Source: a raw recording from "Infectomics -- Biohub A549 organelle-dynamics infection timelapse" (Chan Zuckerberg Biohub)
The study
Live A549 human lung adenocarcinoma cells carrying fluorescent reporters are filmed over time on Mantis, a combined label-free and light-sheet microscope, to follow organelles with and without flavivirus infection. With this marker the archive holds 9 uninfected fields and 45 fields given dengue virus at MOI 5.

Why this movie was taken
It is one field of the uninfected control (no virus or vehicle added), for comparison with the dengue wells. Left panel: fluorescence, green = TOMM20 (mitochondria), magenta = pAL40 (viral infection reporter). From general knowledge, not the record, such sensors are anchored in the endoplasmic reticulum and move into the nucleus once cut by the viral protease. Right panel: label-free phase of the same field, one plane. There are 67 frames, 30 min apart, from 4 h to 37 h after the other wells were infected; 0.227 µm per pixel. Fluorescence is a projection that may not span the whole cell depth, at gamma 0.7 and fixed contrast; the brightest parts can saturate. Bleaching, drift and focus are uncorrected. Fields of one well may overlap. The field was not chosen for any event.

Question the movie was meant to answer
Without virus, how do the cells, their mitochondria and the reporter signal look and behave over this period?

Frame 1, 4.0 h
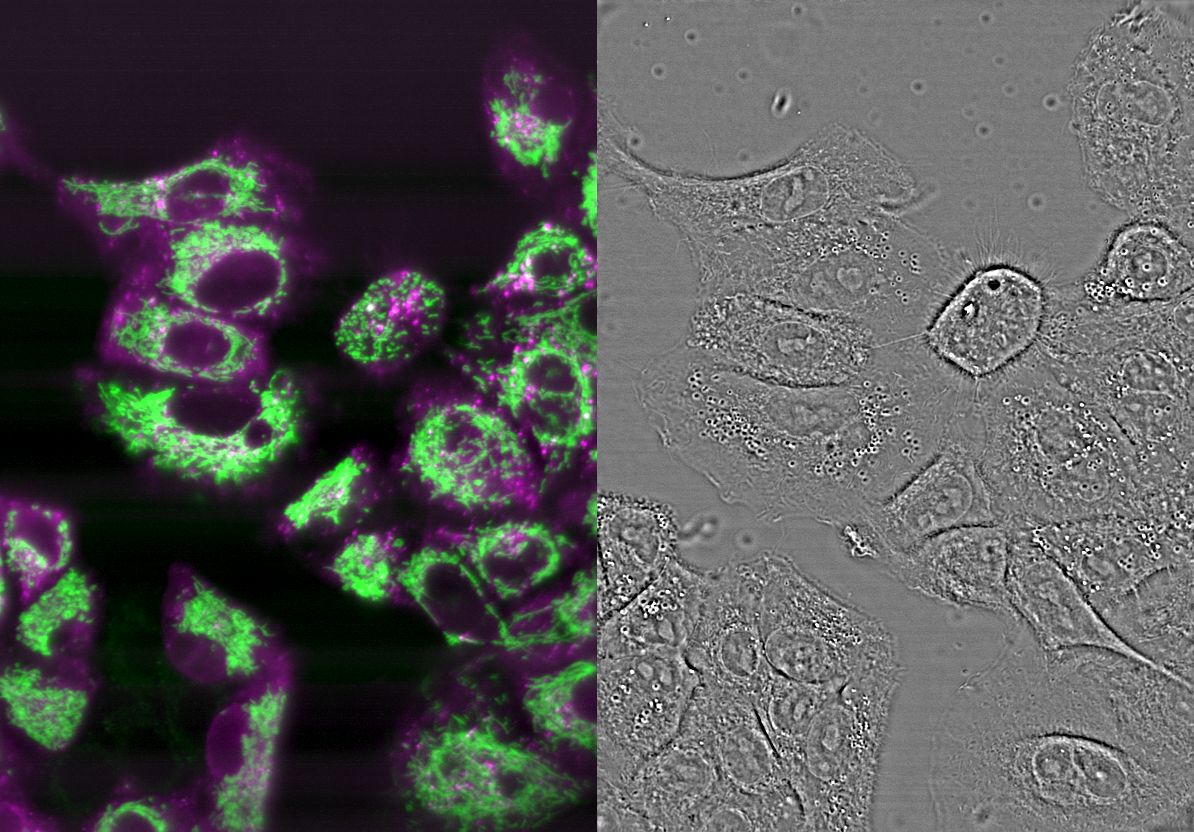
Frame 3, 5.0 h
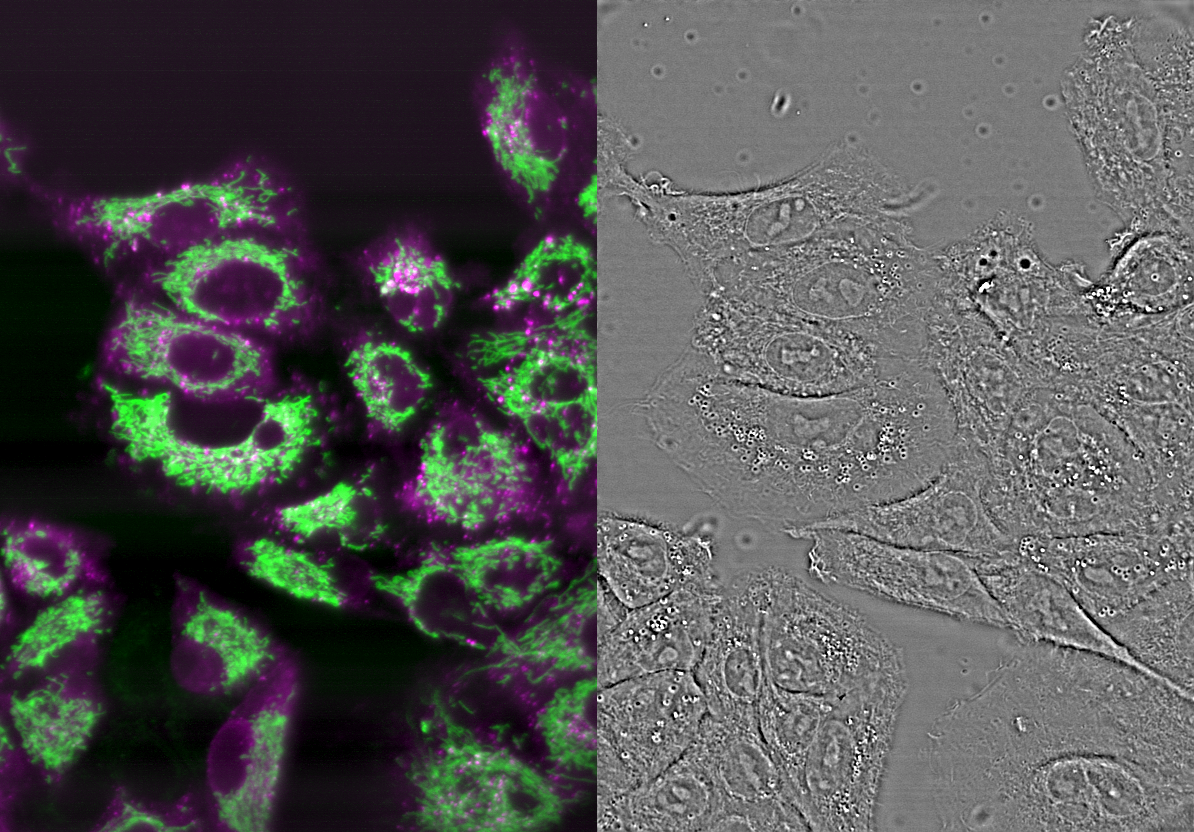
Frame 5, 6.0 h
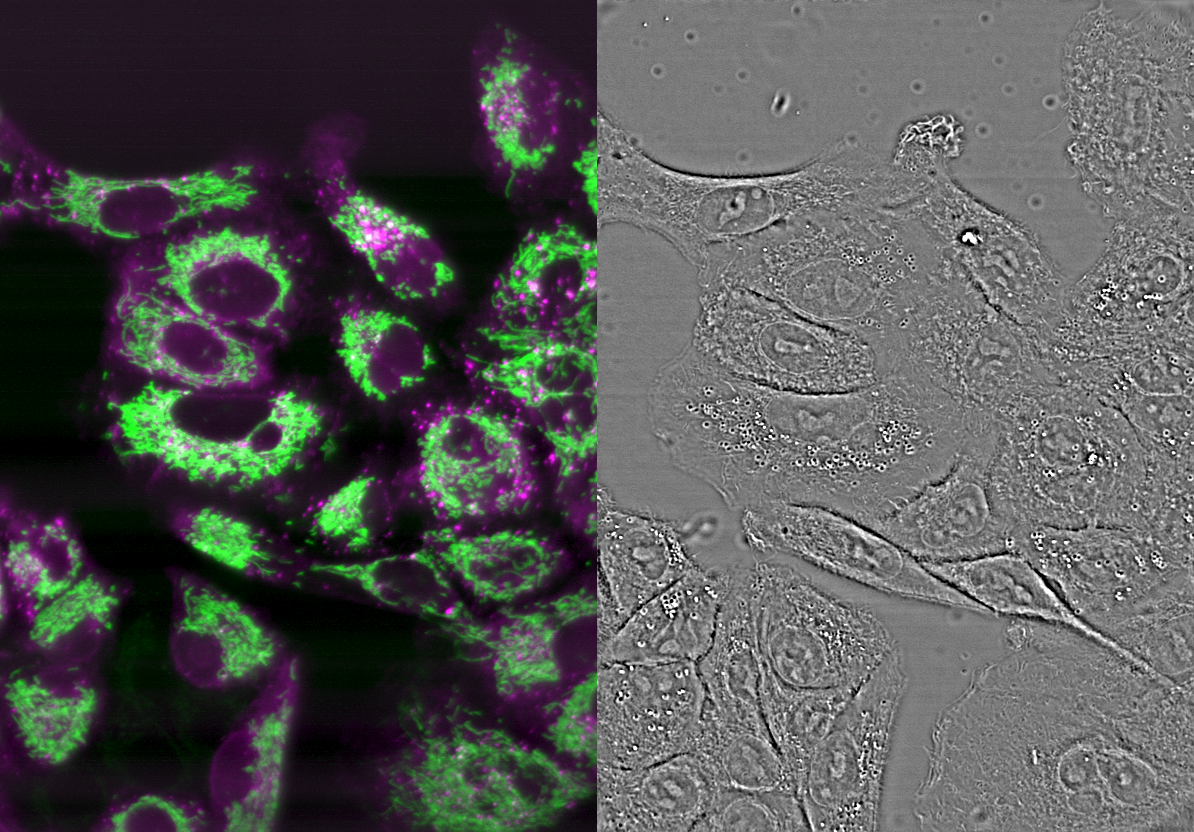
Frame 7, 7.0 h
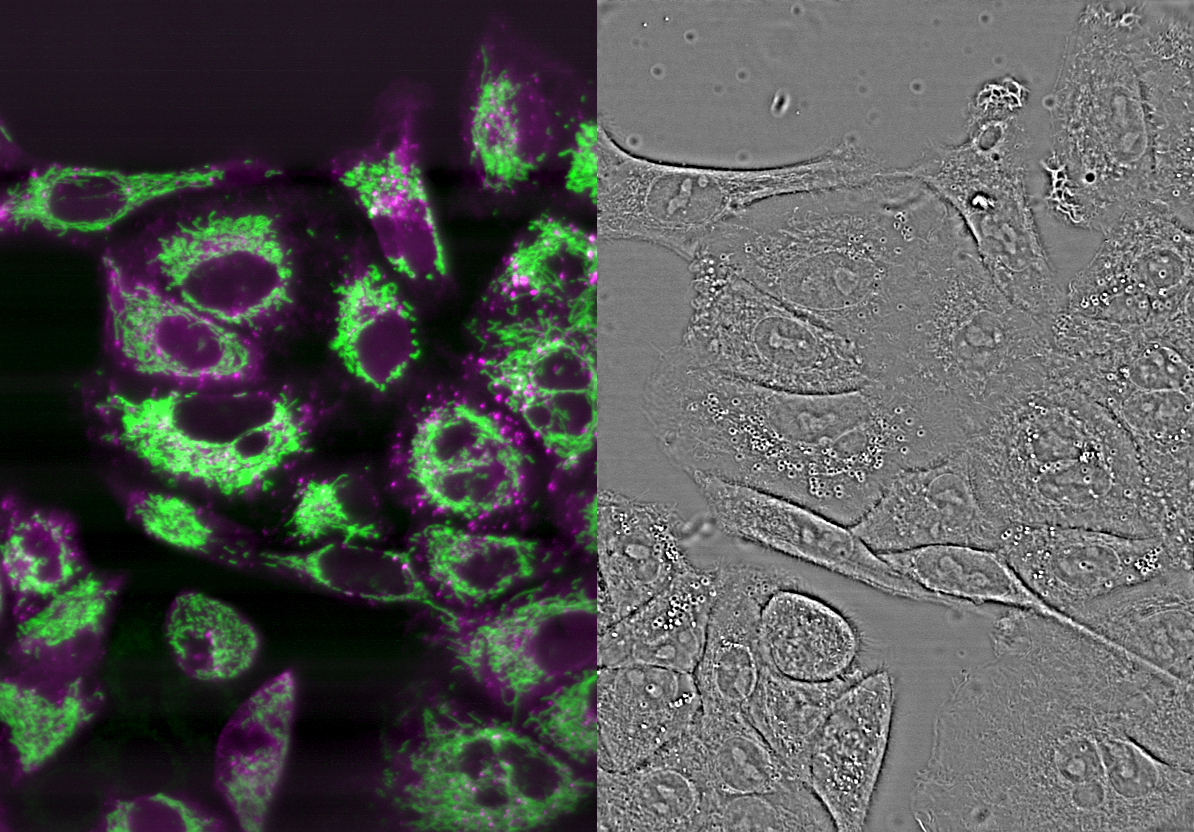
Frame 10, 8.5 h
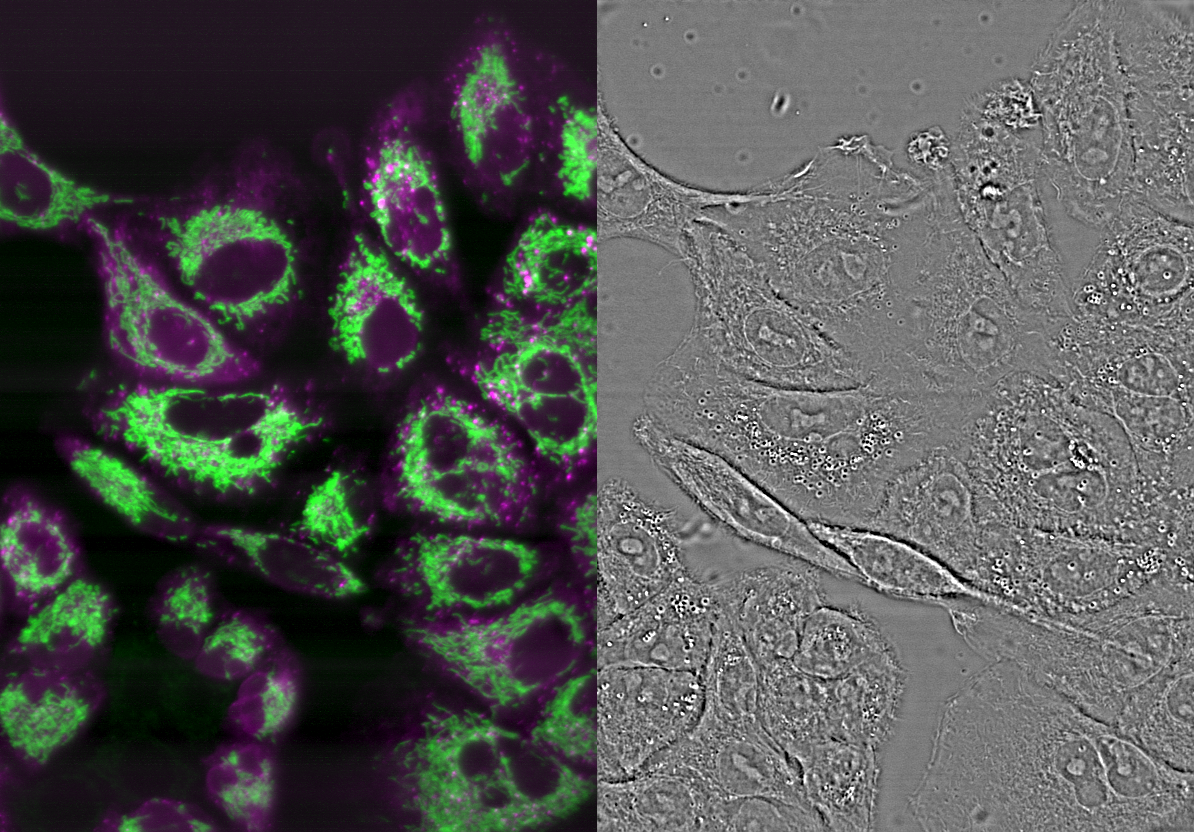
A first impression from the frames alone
Small perinuclear body, mitochondrial mass and droplets appear to swing round the nucleus together, as if the whole assembly rotates. Seen: at 4-8 h the small mitochondria-free circle sits at the lower right of the main nucleus and the mitochondria are heaped below. By about 11 h the circle is below the nucleus, by 14 h at its lower left, and by 16-20 h at its left, with most mitochondria and many droplets now also on the left. The void, mitochondria and droplets therefore shift in the same sense by very roughly a quarter turn over about 12-15 h. The notes treat the polarity changes mainly as organelle repositioning, with rotation only as an alternative. Established: nuclei in spread cells can rotate, driven by dynein and microtubules. Inference: slow rotation of nucleus, centrosome and organelles as a unit could explain several otherwise separate changes. After about 26 h the arrangement becomes a radial halo and the coupling seems lost. Mitochondria sliding round a fixed nucleus, with the void only an uncovered patch, remains possible.

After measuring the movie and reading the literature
Small satellite nucleus swings round main nucleus and back
In one uninfected lung cancer cell, a small body that looks like a satellite nucleus slid about 150 degrees round the main nucleus, which itself turned only about 30-40 degrees; mitochondria and droplets shifted in the same direction by smaller amounts, and the small body and droplets later swung back together.

Untested, so said first: whether the small body contains DNA, what moves it, how the cell outline changes, and whether a second satellite-bearing cell does the same. The account below is of one cell.

The cell is a large, droplet-rich A549 cell in an uninfected well. Beside its main nucleus lies a round body 6-8 µm across with its own outline in phase and few mitochondria. It is most likely a secondary nucleus, although in the first frames it is somewhat brighter in the reporter channel than the main nucleus.

The motion that the first reader saw is real. Between about 4 and 20 h the body goes clockwise from the lower right, through below, to the left of the nucleus, about 150°. Mitochondria shift about 90° and droplets about 80° in the same sense. Hand and automatic picks of the body agree to about 4°, and the mitochondrial angle is stable to mask choice until 25 h.

Rotation as one unit is not supported. Two marks inside the main nucleus give its own turn: the lobed nucleolus about 35-40°, and a second nucleolus on the lower rim about 28°. The body lies right of that rim nucleolus in 9 of 9 frames at the start and left of it in 6 of 6 frames at 17.5-20 h, a slip of about 125°. This is seen in single-plane phase, so the fluorescence projection cannot have made it; the projection may explain why the body is covered in frames 37-43.

A return followed. Between about 25 and 29.5 h the body goes back about 120°, with the droplets, while the nucleoli turn back about 20-30°. The mitochondria become a nearly even halo, so their return cannot be claimed.

How tightly the parts are coupled is uncertain. Step correlations over the whole track exceed every circular shift (0.69 droplets, 0.59 mitochondria), but on the outward leg they are 0.21 and 0.33, and body against nucleolus is 0.11. Cytoplasmic circulation and reshaping by moving neighbours remain about equally likely causes.

No movement of this kind was shown in the three other movies opened, where it could not properly be tested. One other two-nucleus cell in this movie turned its pair by 45-50° late. The record has no paper. The nearest work opened describes faster, one-way nuclear rotation with cytoplasmic circulation in isolated Caco-2 cells. What remains new is a single case of a satellite body slipping round a nearly held nucleus.

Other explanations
1. Rigid rotation of the whole assembly. For: same sense in all parts; body and nucleolar levels correlate at 0.83, though both simply trend. Against: 150°, 90°, 80° and 30-40° are not one angle, and the body crosses a nuclear mark, right in 9 of 9 early and left in 6 of 6 late frames. About 3%. 
2. Cell reshaping or nuclear re-centring as neighbours move, changing organelle direction without circulation. For: an upper neighbour abuts the nucleus to about frame 10, then leaves; another lies at the left around 44-48. Against: does not alone carry the body round. Cell outline not measured, so open. About 45%. 
3. Void is only an uncovered patch, or a different structure at different times. Against: outlined body in phase in most frames. Weak point: covered in fluorescence in 37-43, with no usable position in 39-43. About 5%. A later second void at upper left, from about frame 50, is not the body. 
4. Body is a vacuole. For: no DNA marker. Against: nucleoplasm-like grey and a nucleolus-like spot at frame 47. About 15%. 
5. Imaging artefact. The fluorescence is a projection that may miss depth, so a body sliding over or under the nucleus, or mitochondria crossing it, can open or close the void; this may account for frames 37-43. It cannot create the crossing of the nuclear mark, seen in single-plane phase. Drift cannot change relative angles. No averaging in time is stated. Under 3%.

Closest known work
Nearest opened: PMC12387757 (passages read). In singly isolated Caco-2 cells the nucleus rotates clockwise at about 50°/h with cytoplasm circulating in the same direction, attributed to actomyosin. Same: carcinoma epithelial line, nucleus and cytoplasm moving in one sense. Different: there isolated, persistent and one-directional; here slow, reversing, among neighbours, with a satellite slipping past the nucleus. What is left as new is this slip of a satellite body, in one cell. 
PMC7502055 (passages read): long imaging of micronuclei in HeLa, mostly their fate; my word search found nothing on their path round the nucleus. 
PMC6237597 (abstract only): rotational motion of Caco-2 nuclei in a forming monolayer. 
All ten searches were used; none returned a paper tracking a micronucleus with mitochondria and droplets round a nucleus. The classic fibroblast work on dynein and nuclear rotation was not returned; known from memory only.

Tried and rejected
- Threshold segmentation of the nucleolus failed in many frames; replaced by registration and by the rim-nucleolus track. 
- Nuclear outline from the mitochondrial hole leaked in frames 1-9; not used. 
- Nuclear axis against mitochondrial pole in the dengue field was unstable (round nuclei, weak poles); no conclusion drawn. 
- Satellite search in the dengue field gave no track and had no positive control; no conclusion drawn. 
- Hole-pair tracking in a second multinucleate cell merged the two nuclei in many frames; only the separated frames are used. 
- First reader's 'coupling lost after about 26 h' replaced by a return swing for body and droplets.
- My earlier statements that the mitochondria also return and that nine searches were used are withdrawn.

